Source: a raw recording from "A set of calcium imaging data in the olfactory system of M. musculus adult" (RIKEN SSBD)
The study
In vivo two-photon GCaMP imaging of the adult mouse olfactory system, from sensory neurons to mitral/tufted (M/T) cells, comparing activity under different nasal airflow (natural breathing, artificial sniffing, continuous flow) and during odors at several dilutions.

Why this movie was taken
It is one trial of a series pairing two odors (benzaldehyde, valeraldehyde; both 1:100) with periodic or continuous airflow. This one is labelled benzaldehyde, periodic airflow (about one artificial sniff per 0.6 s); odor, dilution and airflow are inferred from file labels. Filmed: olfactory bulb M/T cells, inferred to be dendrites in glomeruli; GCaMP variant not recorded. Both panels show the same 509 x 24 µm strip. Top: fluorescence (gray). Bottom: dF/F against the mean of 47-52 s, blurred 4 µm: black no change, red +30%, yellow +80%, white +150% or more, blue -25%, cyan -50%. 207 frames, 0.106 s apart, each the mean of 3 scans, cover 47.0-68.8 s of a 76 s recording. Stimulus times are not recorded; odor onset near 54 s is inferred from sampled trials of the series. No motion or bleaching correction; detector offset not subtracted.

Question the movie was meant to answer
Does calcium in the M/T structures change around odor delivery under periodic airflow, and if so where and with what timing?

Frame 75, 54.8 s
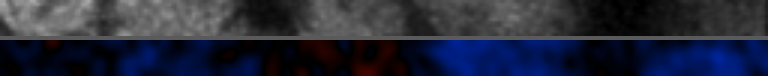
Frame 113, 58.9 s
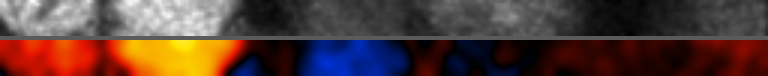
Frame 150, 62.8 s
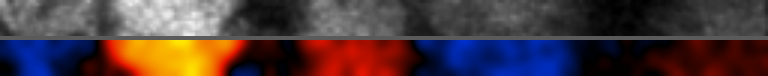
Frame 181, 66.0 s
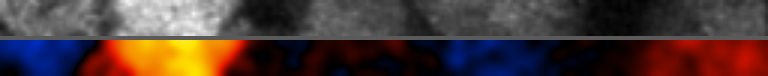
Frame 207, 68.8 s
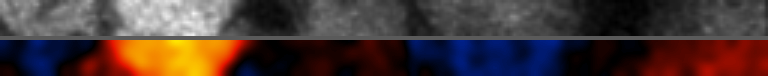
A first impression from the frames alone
One glomerulus keeps its odor-level calcium for about 8 s after the strip-wide switch but loses its sniff rhythm within about one sniff. Seen: from about 61.0 s the other tufts change sign or level, while the second tuft stays about 55–65% above its mean to the last frame. The kymograph shows clear 0.6 s bands up to about 61 s and almost none after. The dim end still bursts with each sniff, so airflow pacing continues. Level and rhythm therefore separate in the same dendrites. Saturation is unlikely, because the earlier peak was higher and rippled. Inference: a sniff-independent drive replaces sniff-gated input, such as a self-sustaining external tufted/M/T plateau, glutamate spillover or tonic sensory firing from retained odorant. Retained odorant alone might be expected to leave some airflow modulation.

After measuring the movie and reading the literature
After odor, sniff rhythm weakens and shifts half-cycle
After benzaldehyde ends, one cluster of mouse olfactory nerve-cell branches stays almost as bright as during the odor for about 8 seconds, while its ripple at each artificial sniff shrinks to about a quarter and comes almost half a cycle out of step with before, although neighbouring clusters keep their timing.

No test here reaches the cause: sensory axons, glutamate and the odor valve were not recorded. What follows separates what is seen from what is inferred.

Five tufts of mitral/tufted dendrites, probably five glomeruli, cross this strip. Before odor most pulse with each artificial sniff. Benzaldehyde raises the second tuft from 94 to 188 brightness units, and it still pulses during odor (amplitude 12.7). Near 61 s the other tufts switch level, but this one stays at 179-181 to the last frame, while its pulse drops to about 3. The fifth tuft pulses harder than before, so airflow is still paced.

The rhythm is not lost outright. The residue is shifted by 168 degrees, opposing the earlier rhythm in 11 of 11 cycles. Part of that shift was present during odor, and the data cannot tell sign reversal from a delay of about a quarter second.

The plateau occurs in 3 of 3 benzaldehyde trials, including one without sniff pulses, and 0 of 3 valeraldehyde trials. The weakened, shifted ripple of this tuft occurs in 2 of 2 periodic benzaldehyde and 0 of 2 periodic valeraldehyde trials. Across all tufts, the near-half-cycle shift appears in the six tuft-trials most strongly driven by the given odor and in none of the other fourteen, a grouping made after seeing the data. It appears whether the tuft stays bright or falls below baseline, so high calcium is not required. Against a single story, ripple size falls in only four of the six; the valeraldehyde-driven tuft keeps 85-87%.

Clipping, drift, texture change, sniff-locked motion, haze and neighbour bleed-through do not account for it, nor can averaging three scans shift one tuft alone. All trials are one field in one animal.

My preferred explanation is persistent odorant or transduction in the sensory neurons, giving tonic drive that occludes the usual airflow response. A plateau generated within the bulb is the main rival and cannot be excluded. Odor pulsing very probably ended near 60.5-61 s, since 0.6 s ripple under continuous airflow stops then.

Persistent activity after odor is known. The nearest paper I opened, PMC8059884, describes odor-specific tonic input without respiratory coupling, and PMC13066794 describes post-odor glomerular activity, mostly inverted in sign. What is left as new is the post-odor phase shift of the clean-air sniff ripple in strongly driven tufts. The likely source paper, Iwata 2017, was unavailable, and its Figure 8/S8 may plot these very traces.

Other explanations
1. Bulb-intrinsic plateau (external tufted/M-T self-excitation, metabotropic glutamate, spillover), about 28%. For: non-decaying; persistent mitral discharge after odor is a titled finding (Matsumoto 2009, cited in a check, not opened). Against: does not by itself explain the phase shift in T1 and T4, which have no plateau. Untested.

2. Indicator compression with otherwise normal sniff input, about 8% as main cause, possibly contributing to T2's amplitude loss. Against: at nearly the same brightness the ripple was 12.7 in odor against 3; static compression does not shift phase; T1 weakens at low brightness. Caveat: odor pulses may be a stronger input than clean-air sniffs. Slow calcium or indicator kinetics at high load could delay T2, but T1 and T4 shift at low brightness.

3. Odor still delivered after 61 s, about 5%. Against: pulses stop in every tuft under continuous flow; T1 drops from 127-139 to 82-87 in 3 of 3 benzaldehyde trials. Reported against: T3 and T5 step up at offset in both periodic benzaldehyde trials but not in the continuous one. No valve record.

4. Sniff-locked inhibition cancelling otherwise intact excitation, about 7% as the whole cause. For: T5 grows 1.5-1.8-fold after benzaldehyde, but also 1.3-fold after valeraldehyde without changing T2's timing.

5. Motion, focus, clipping, haze or neighbour bleed-through, under 2%: tested by drift, texture, sniff-locked motion and subtraction; the shift remains 119-157 deg in T1 and T2 after subtraction.

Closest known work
NEAREST OPENED: PMC8059884, in passages: glutamate onto M/T dendrites. Some responses return slowly after offset; in awake mice the same glomerulus can be respiration-coupled for one odor and tonic for another. Same: odor-specific tonic drive lacking respiratory coupling. Differs, and left as new: here the odor response itself is rhythmic, and the weakening with a near-half-cycle phase shift of the clean-air sniff ripple comes after odor.

PMC13066794, opened in passages: M/T dendrite GCaMP6f in mouse glomeruli; odor information for 10-15 s after single odors, longer with repeats. Differs: post-odor pattern mostly the inverse of the odor pattern (as T1 here), whereas T2 keeps the same sign; no sniff-phase analysis in the passages read.

PMC8578712, opened in passages: inhalation-linked transients replaced by tonic signal under glutamate blockers.

PMC7378796, opened in passages: baseline sniff locking of sensory neurons and M/T cells; no post-odor loss there.

PMC5890244, PMC3578271, PMC3027679, opened in passages: M72 cells with benzaldehyde as a ligand; OFF juxtaglomerular cells; nasal flow entraining M/T cells. None of these passages reports it. PMC4585128 and PMC8275716: opened, search words gave no match.

NOT OPENED: Matsumoto et al. 2009, 'Odor-induced persistent discharge of mitral cells in the mouse olfactory bulb' (reference), whether sniff locking was lost there is unknown to me; PMC3761593, Patterson et al. 2013, odor afterimage (not in the open collection).

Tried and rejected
Display clipping, drift, texture change and duplicate frames rejected. Sniff-locked motion, dark-gap haze and T3 bleed-through tested and insufficient. 'Rhythm abolished' rejected: a residue three times the largest off-frequency value remains. 'High calcium hides the rhythm' rejected as sufficient. A changing reference tuft rejected: T5 shifts at most 5 deg in the four periodic trials. My earlier reading of T4 with valeraldehyde as a plain counterexample is narrowed: it contradicts the amplitude loss but shares the phase shift.

Could processing have made it? Frames average three scans, 5.7 frames per sniff, which damps ripple equally before and after and cannot shift one tuft's phase. Smoothing, 8-bit display and gamma are fixed within a movie. The excerpt ends at 68.8 s, so the plateau's end is unseen. Pre-odor T2 is 73-94 in the benzaldehyde trials against plateaus of 158-186, so it does end between trials if file numbers follow time (inference). Absolute brightness was not compared between the odor series: the field shifted 6-8 px and levels changed.

